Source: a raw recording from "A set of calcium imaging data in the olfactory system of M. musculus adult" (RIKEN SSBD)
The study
Two-photon GCaMP imaging in living adult mice of sensory neurons, their axon terminals in olfactory bulb glomeruli, and mitral/tufted cells, comparing activity during nasal airflow and during odors at several dilutions.

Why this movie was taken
It is one trial of a series that pairs acetophenone 1:100 or guaiacol 1:1000 with continuous or periodic (artificial sniff) airflow. This one is labelled acetophenone 1:100, continuous airflow; the odor itself may be pulsed. The signal is from mitral/tufted cells, probably dendrites in glomeruli (inferred); GCaMP variant not recorded. Both panels show the same 509 x 24 µm strip, 0.66 µm per pixel, enlarged 3x. Top: fluorescence (gray, brighter when calcium rises). Bottom: dF/F against the mean of 47-52 s, blurred by 4 µm: black no change, red +30%, yellow +80%, white +150% or more, blue -25%, cyan -50%. Detector offset was not subtracted. Each of 207 frames averages 3 scans, 0.106 s apart, covering 47.0-68.8 s of a 76 s recording. Stimulus times are not recorded; odor onset near 54 s is inferred from other trials sampled in the series. No breathing trace and no motion or bleaching correction, so shifts of the tissue can mimic signal changes.

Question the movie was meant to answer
Does fluorescence along the strip change around the presumed odor time under continuous airflow, and if so where, in which direction and with what time course?

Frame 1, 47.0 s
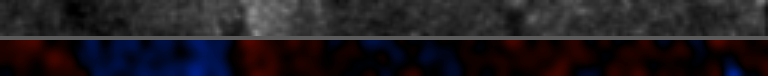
Mitral and tufted cells, the output neurons of the olfactory bulb, are being filmed, probably where their apical dendrites branch inside glomeruli. From other work, each glomerulus collects axons from sensory neurons expressing one receptor type. Their glutamate depolarizes the dendritic tufts, calcium enters, and GCaMP brightens, while periglomerular and granule cells inhibit the same output cells, so an odor can raise activity in one glomerulus and lower it in another. Sensory neurons can also respond to airflow itself, so steady flow may set a tonic drive without the rhythm of sniffing. This trial asks what acetophenone adds to that background.

At 47.0 s, before the presumed odor, the neuropil shows resting fluorescence throughout, with one brighter patch about 30 µm wide that may hold denser or more strongly labelled dendrites, or a higher resting calcium level. Beside it, a stretch of roughly 100 µm, about the width of a mouse glomerulus, sits mildly below its own 47-52 s mean, whereas most other tissue stays close to baseline. Because the dip fills one coherent domain, its dendrites probably share fluctuating activity, being momentarily quieter than they will be on average over the next five seconds. Tissue shift could also produce this, and a single frame cannot separate the two.

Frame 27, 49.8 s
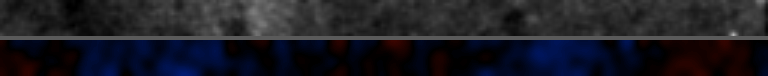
Before any presumed odor, the output neurons already fluctuate in separate domains. The roughly 100 µm domain that was dim at 47.0 s brightens as one block, with steep borders, to about 14% above its mean at 47.5 s and is nearly back within 0.2 s. It is slightly dim around 48.4-48.8 s, rises weakly at 49.1 s and is dim again from 49.4 s. A second broad stretch, beyond the dark gap in the neuropil, brightens by about 5% at 48.7-48.8 s and is below its mean by 49.0 s. The two do not rise and fall together, which fits separate glomerular inputs, each probably shared by its own sister dendrites. This spontaneous or airflow-driven activity is the background any odor response must exceed.

A compact structure several micrometres across, cut by the strip edge, is bright at 48.8 s but back at rest in the next frame, and it brightens more weakly in other isolated frames. GCaMP normally clears too slowly for that, so a small structure slipping in and out of the strip as the tissue jitters is likelier than a spike burst.

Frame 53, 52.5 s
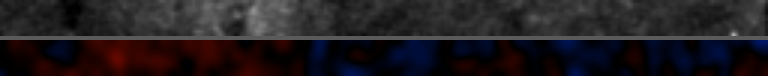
The output neurons are still in their pre-odor state, with weak, patchy fluctuations and no sustained response. The first domain, about 100 µm across, stays mostly below its mean until 50.4 s, is mixed for about two seconds, then is about 6-7% above its mean at 52.4-52.5 s, with the adjoining bright patch weakly positive too. Its dendrites may be gaining shared tonic drive from airflow, but this is smaller than the brief rise already seen at 47.5 s and comes before the presumed odor.

The compact structure is bright again at 51.1 s, mostly for that one frame, and flickers between later frames without a calcium-like decay. The near part of the domain beyond the dark gap is about 5% up at the same moment, as it was at 48.8 s, but across this baseline the two do not vary together. A brief tissue shift, bringing more of this edge-cut structure into view, therefore remains likelier than shared excitation.

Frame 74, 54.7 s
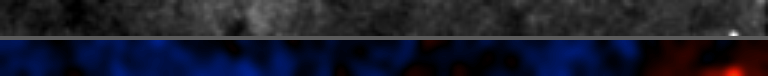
The output neurons' resting calcium appears to sink, first at one end of the tissue and then more widely. The mild rise in the first domain at 52.5 s is gone by 52.7 s, so it was not growing tonic drive. Neuropil at the end opposite the compact structure drops to about 6% below its mean at 53.2 s, while the bright patch is briefly 5-8% above. From 53.6 s the first domain and the patch also turn negative, by up to 7-9% around 54.0-54.2 s, with a weaker dip across much of the strip by 54.4 s. Reduced tonic input or inhibition could do this, as could axial movement; bleaching alone should be more gradual. The dip starts before the presumed odor, so acetophenone cannot be credited.

The compact structure is bright at 53.6 s while its surroundings stay near their mean, and again at 54.7 s, now with a rise of about 3-4% around it. That is within earlier swings, so it may be either the start of a local response or another fluctuation.

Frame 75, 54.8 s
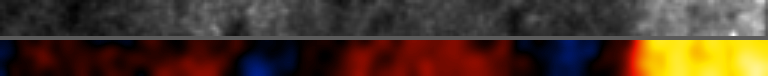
A whole group of output-neuron dendrites switches on together: within one frame (about 0.1 s), a stretch of roughly 90 µm at the strip's end jumps from mildly positive to about 80-100% above baseline. Its sharp border and near-uniform rise suggest one glomerulus, probably receiving a synchronous sensory volley amplified by tufted-cell and shared dendritic excitation. The compact structure keeps its place and the jump far exceeds earlier swings, so tissue shift is unlikely to explain it. Coming shortly after the presumed onset, this is probably the start of an acetophenone response.

The mild brightening at 54.7 s filled the same stretch, so it was likely the foot of this rise. The "domain beyond the dark gap" was at least two units, since its nearer part stays slightly below baseline. Most of the wider dip has also turned weakly positive, arguing against sustained inhibition there, though that change is within earlier flicker.

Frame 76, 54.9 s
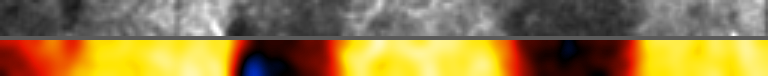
Two more groups of output-neuron dendrites have joined the response: stretches each roughly 100 µm long go from weakly positive to about 80-100% above baseline in one frame, about 0.1 s after the strip-end unit, which holds its level. In the raw fluorescence both brighten without their landmarks moving. Their steep borders and glomerular width suggest three strongly active glomeruli, probably driven by receptor types that acetophenone 1:100 engages with slightly different latencies. Neuropil at the opposite end rises only about 30-50%, perhaps a weaker or partly sampled unit.

The two stretches between the active units stay near baseline, with small dips already present at 54.8 s. This selectivity argues against tissue shift or a field-wide brightness change, and shows no new inhibition in the gaps; they may be poorly tuned glomeruli or tissue between them. The weak positive change at 54.8 s, which I called flicker-sized, now looks like the foot of this rise where the units ignited.

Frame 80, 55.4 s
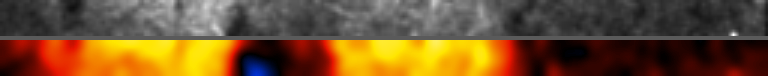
Each group of dendrites completes one full rise and much of its fall, on its own schedule. The two later units, the far one being the domain that fluctuated before the odor and the other lying midway toward the strip end, climb to about 150% above baseline at 55.1-55.2 s, then fall back to about 70% by 55.4 s. The strip-end unit, first to ignite, is already falling at 55.0-55.1 s while they rise, and is within about 5% of baseline by 55.4 s. It leads by roughly 0.1-0.2 s both going up and coming down, as expected if one brief odor-driven sensory volley reaches each glomerulus with its own delay; local inhibition may help shorten the early unit's response. In other work, onset latency also differs between glomeruli over about 150 ms (PMC6397951).

The opposite end and the edges of the intervening stretches rise and subside with the big units, consistent with weak input or scattered light. A small spot at the margin of the bright patch stays below baseline, too local to show inhibition of a glomerulus. One cycle cannot yet tell a single volley from a repeating drive.

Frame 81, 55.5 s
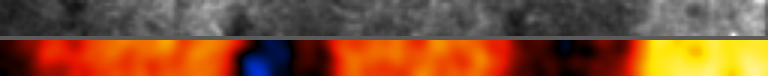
The first-responding glomerular unit fires again: from about 5% above baseline at 55.4 s, its dendrites jump to about 90% in one frame, matching their first rise and filling the same roughly 90 µm stretch. The compact structure stays in place, arguing against tissue shift. This second ignition comes about 0.6 s after the first, so the earlier fall was the end of one cycle.

The two later units keep falling, to about 45%, so a common brightness change is excluded. A renewed sensory volley is the likeliest drive. Since no such large cycle appeared before the odor although the airflow was already on, a second pulse of odor is the simplest source; breathing that modulates odor flow, or a circuit oscillation, remains possible. One repeat does not establish a rhythm, but if the other two units re-ignite within about 0.1-0.2 s, a shared rhythmic drive with unit-specific latency becomes likely. The stretch holding the bright patch sinks only slightly below baseline, too little to call inhibition.

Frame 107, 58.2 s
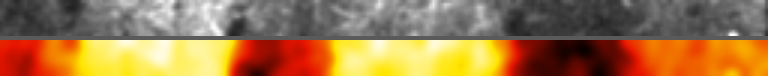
The odor response is sustained and strictly rhythmic. Between 54.8 and 58.2 s each active group of dendrites fills with calcium and partly clears it six times, about once every 0.6 s. The two later units swing together between about 35-45% and 120-147% above baseline, and the strip-end unit between about 20% and 120%, leading them by roughly 0.15 s in every cycle. The opposite end follows weakly in step with the later units. Under continuous airflow these units showed no such rhythm before the odor, and the spacing matches the 0.6 s artificial-sniff interval used elsewhere in the series, so repeated odor pulses are the likeliest drive; breathing need not be invoked. In other work, mitral and tufted cells follow odor pulses at 2 Hz and faster (PMC9145232).

Peaks in the two later units decline only modestly, from about 147% to 125%, so adaptation is slight. Meanwhile the stretch holding the bright patch, silent at first, creeps up from baseline at 56.5 s to an average of about 15%, while the stretch beside the strip-end unit gains less. This may be slow recruitment, though axial drift is possible.

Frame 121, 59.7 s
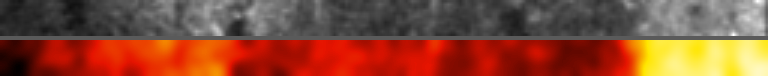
The output neurons keep cycling at the same pace, two more full cycles passing since 58.2 s and a ninth beginning. The strip-end unit peaks near 115% above baseline at 58.6 and 59.2 s and is at 103% again by 59.7 s; the two later units peak near 130% at 58.8 s and at about 105-127% at 59.4 s, falling to 25-40% in between. The order never changes: at 59.2 and 59.7 s the strip-end unit is high while the others are low, and at 59.5 s it has fallen while they are still up. An odor pulse every 0.6 s, reaching each glomerulus with its own latency, remains the best explanation. The middle unit's peaks now shrink slowly, while the far and strip-end units hold, so adaptation is unit-specific and mild.

Between the active units, a second, slower process continues. The stretch holding the bright patch averages about 20% above baseline and no longer returns to zero in the troughs, and the stretch beside the strip-end unit reaches about 15-19%. Their dendrites are probably being recruited gradually, although focus drift cannot be excluded.

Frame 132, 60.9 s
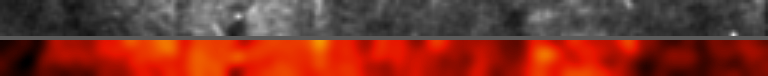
The rhythmic response reaches its tenth cycle while the slower activity between the units overtakes it. The strip-end unit peaks near 115% above baseline at 59.8 and 60.4 s, each time followed 0.1-0.2 s later by the two later units, the far one at about 130% and the middle one at 105-115%. By 60.9 s all three are falling: the strip-end unit is near 12%, the middle unit 25% and the far unit 34%. The fixed spacing and order through ten cycles point to pulsed odor input, with latency set by each glomerulus.

The two stretches that hardly followed the pulses are now as bright as or brighter than the responders. The stretch holding the bright patch has climbed steadily to about 36%, and the stretch beside the strip-end unit from about 10% at 59.1 s to 32%. These dendrites do not copy the pulses, so scattered light cannot explain their gain; slow or delayed excitation of other glomeruli is more likely. Fine detail also emerges there, from processes filling with calcium or from a change of focus.

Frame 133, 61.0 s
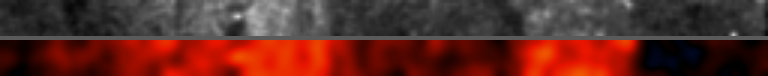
The output-neuron groups that followed the odor pulses are losing calcium, while the territories between them keep theirs, so the map of activity is inverting. Within about 0.1 s the middle unit falls from about 25% to 11% above baseline, the far unit from 34% to 20%, and the strip-end unit from 12% to near zero, with part of it slightly below. The stretch holding the bright patch stays at about 35% and the stretch beside the strip-end unit at about 31%, and their borders stand out because the cycling units around them are fading.

The fall continues the decay from the last peak at 60.5-60.6 s and is no faster than earlier troughs, so clearing calcium explains it without tissue movement. The bright territories are different ones, holding a slow response of their own rather than residual calcium from the cycles. Inhibition of the strip-end unit cannot be judged from one frame at baseline.

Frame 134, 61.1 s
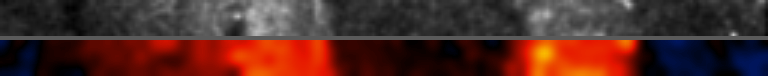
The odor rhythm appears to have stopped. After ten evenly spaced cycles the strip-end unit was due to rise again by about 61.0 s, but its dendrites keep losing calcium and are now about 4% below baseline, with several patches lower. The middle unit has fallen to about 4% and the far unit to about 14%. The simplest reading is that the train of odor pulses, about six seconds long, has ended and no new volley arrives; one missing beat cannot exclude a longer pause.

The two stretches that did not follow the pulses remain raised at about 35-40%. The one beside the strip-end unit has edged up from 31%, with a patch near its border toward the middle unit reaching about 65%; a few dendrites may be especially active there, or more of them in focus. Since these stretches stay bright while both neighbours fade, a field-wide loss of focus or of airflow drive is unlikely to explain the decline.

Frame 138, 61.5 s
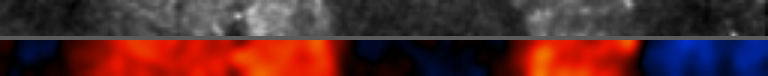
With the pulses over, the output-neuron groups separate into distinct after-responses. The far unit, which had cycled strongly, reaches a low of about 11% above baseline at 61.2 s and then climbs slowly to about 27% at 61.5 s. The rise is gradual and no leading volley precedes it, so its dendrites probably receive late excitation or are released from inhibition. Thin oblique processes become clearer within it, filling with calcium or coming into focus.

The middle unit settles at baseline, while the strip-end unit sinks to about 10-11% below it, nearly uniformly and with a sharp border. Its immediate neighbour is still about 32% above baseline, so the dip belongs to this unit. Withdrawal of tonic airflow drive or inhibition could cause it; in other work, suppressed calcium in these cells nearly always accompanies reduced glutamate input (PMC8059884), which favours lost drive.

The two stretches that ignored the pulses hold steady at about 32-38%. Their plateau is a separate, slow response, not calcium left from the cycles.

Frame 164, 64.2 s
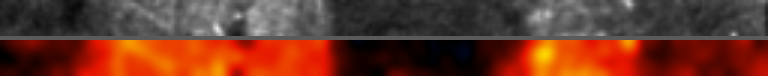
The strip-end unit recovers slowly from its post-odor dip while other territories hold or build a plateau. Its calcium, about 10% below baseline until 61.9 s, is back at baseline near 62.9 s and about 10% above it by 64.2 s. Its earlier ignitions took about 0.1 s, so this ramp probably reflects returning tonic airflow drive or inhibition wearing off, rather than a new volley. The middle unit, which had cycled just as strongly, stays within a few percent of baseline, so its response has simply ended.

The far unit climbs gradually from about 30% to 45%, its oblique processes still visible, giving these dendrites a second, slow response after the fast cycles. The stretch holding the bright patch stays at about 30-37%. The stretch beside the strip-end unit rises from about 30% to 45%, flickering to about 50% at 63.9 s without a regular beat. Such long elevation, in territories that mostly did not follow the pulses, suggests continuing input or persistent local excitation. No large cycle returns in any frame, consistent with the odor pulses being over.

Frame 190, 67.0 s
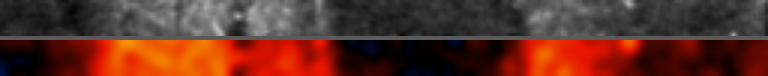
The output neurons hold a glomerulus-specific elevation with no return of the cycles. The far unit becomes the most active: its dendrites rise from about 45% to a peak near 64% above baseline at 65.0 s, stay around 50-55% until 66.9 s, and are at about 44% by 67.0 s. It both followed the pulses and now outlasts them, so its slow phase is probably driven differently, by residual odor, ongoing airflow drive or slow dendritic excitation. The adjoining stretch with the bright patch stays near 35-40%, then eases to about 28%.

The stretch beside the strip-end unit flickers between about 33 and 48%, with one brief rise to 56% at 66.0 s, and ends near 32%. Its bright spots come and go with fine detail, so small focus shifts may contribute.

The strip-end unit peaks near 18% at 65.3 s and falls back to about 8%. The middle unit gains less than 10% over the same period and the opposite end about 15%, and both return to baseline. This shared, shallow swing is probably weak tonic input or axial movement rather than glomerular signalling.

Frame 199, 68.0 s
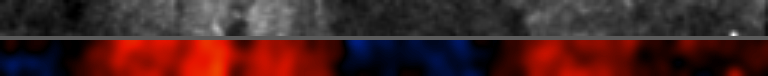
The sustained after-response is now waning across the output neurons. The far unit falls from about 44% above baseline to 29% by 67.5 s, rebounds briefly to 35% at 67.8 s and is near 24% at 68.0 s. The stretch beside the strip-end unit drops from about 32% to 16% by 67.7 s, flickers up to 27% and returns to 17%. The stretch holding the bright patch eases least, from about 28% to 22%, with the side toward the middle unit falling further. Residual drive is probably decaying at different rates, with calcium clearing as firing drops.

Some of the fall is shared. The middle unit and the opposite end slip to about 3% below baseline, small changes that reduced tonic airflow input, slow axial drift or bleaching could produce.

The strip-end unit stays weakly positive, about 4-9%. Its compact structure brightens in separate frames without recruiting its surroundings, so it is not a new volley and may be edge movement.

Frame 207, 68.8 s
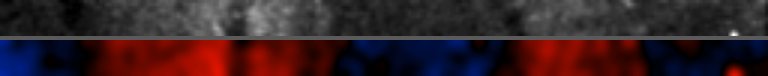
The output neurons end the movie still losing their after-response, with no new volley. The far unit holds at about 28-29% above baseline until 68.5 s, then falls to about 15% by 68.8 s, so its earlier rebound did not last. The stretch holding the bright patch eases to about 8-15%. The stretch beside the strip-end unit dips to 8% for one frame at 68.4 s, recovers to about 20% and ends near 14%, which is only flicker around its decline. The strip-end unit is back at baseline, while its compact structure still brightens alone.

The opposite end sinks to about 9-10% below baseline and the middle unit to about 5% below, so bleaching, slow axial drift or reduced tonic input probably adds to the decline.

Overall, the trial shows ten fast excitation cycles about 0.6 s apart in three units, beginning near the presumed odor onset, and a slower rise in the stretches between them and later in the far unit, outlasting the cycles by several seconds. The even spacing, absent before and after, suggests odor pulses rather than breathing, but without a stimulus record this remains inference.

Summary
Mitral and tufted cells carry odor information out of the olfactory bulb. In other work, their dendrites within one glomerulus share receptor-specific sensory input, shaped by local inhibition. Before the presumed odor (47.0 to about 54.7 s), their calcium fluctuated weakly in patches, the largest a brief 14% rise in one domain at 47.5 s. At 54.8 s a strip-end unit about 90 µm wide ignited within one frame; two more units, each 100-115 µm wide, followed at 54.9 s and peaked near 150% above baseline. All three then cycled ten times, about every 0.6 s, until 60.6 s, the strip-end unit always leading by about 0.15 s. Repeated odor pulses reaching glomeruli with different latencies are the likeliest drive. A slower process ran alongside: the two stretches between the units, nearly silent at first, rose gradually from about 57 and 59 s and held about 30-50% after the cycles ended. The middle unit returned to baseline, the strip-end unit dipped to about 11% below it at 61.5 s and recovered by 62.9 s, and the far unit, after a low at 61.2 s, rose slowly again to a peak of about 64% at 65.0 s. All declined by 68.8 s without another volley.

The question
Yes for where, direction and time course; the cause remains inferred. Fluorescence rises near the presumed odor time in discrete glomerulus-sized stretches: 54.8 s shows the strip-end unit and 54.9 s the next two. Three units show fast excitation in ten cycles until 60.6 s; two intervening stretches show a slow rise and plateau instead; the far unit shows both. The only clear decrease is the strip-end unit's shallow dip, seen at 61.5 s. Sharp borders, unit-specific timing and a repeat trial with the same pattern make tissue shift a poor explanation for the large rises, though it could cause small or broad changes and the single-frame flicker of the compact edge structure. The cycle spacing matches the 0.6 s sniff interval of the series and is absent before and after the odor, which points to pulsed odor rather than breathing. Guaiacol trials excite these territories differently, which supports odor-specific activity, but without stimulus times or a blank trial the movie alone cannot prove that acetophenone caused it. Because detector offset was not removed, true relative changes may be larger.

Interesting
1. The leader unit peaked 0.1-0.2 s before the others in all ten cycles, and again in a repeat trial. Glomeruli may encode odor by latency to each pulse even without sniff-paced airflow; in other work, onset latency is set by glomerulus over about 150 ms (PMC6397951). High confidence in the order; the odor-pulse drive is probable. Record the odor valve or a photoionization signal with respiration, and vary pulse spacing: cycles should follow the pulses.

2. After its last peak the leader alone dipped for about two seconds. The repeat trial shows the same dip, and in a periodic-airflow trial this unit follows each airflow pulse before the odor but is strongly depressed for about a second after it. Temporary loss of airflow-driven input therefore fits well, in line with evidence that suppressed calcium usually tracks reduced glutamate (PMC8059884); local inhibition is not excluded. Moderate confidence. Image glutamate release and output dendrites together in this glomerulus, with the airflow briefly stopped.

3. Fast and slow responses occupy partly complementary glomeruli: the stretches that ignored the pulses carry much of the after-response. The stretch beside the strip-end unit rises slowly in three acetophenone trials but follows each pulse of guaiacol, so it is probably a working glomerulus with different tuning. The far unit's late rise is weaker in the repeat. High confidence in the pattern, low in its cause: slow excitation, disinhibition or residual odor. Image sensory terminals and output dendrites together while measuring odor clearance; a plateau without terminal activity would point to the bulb circuit.

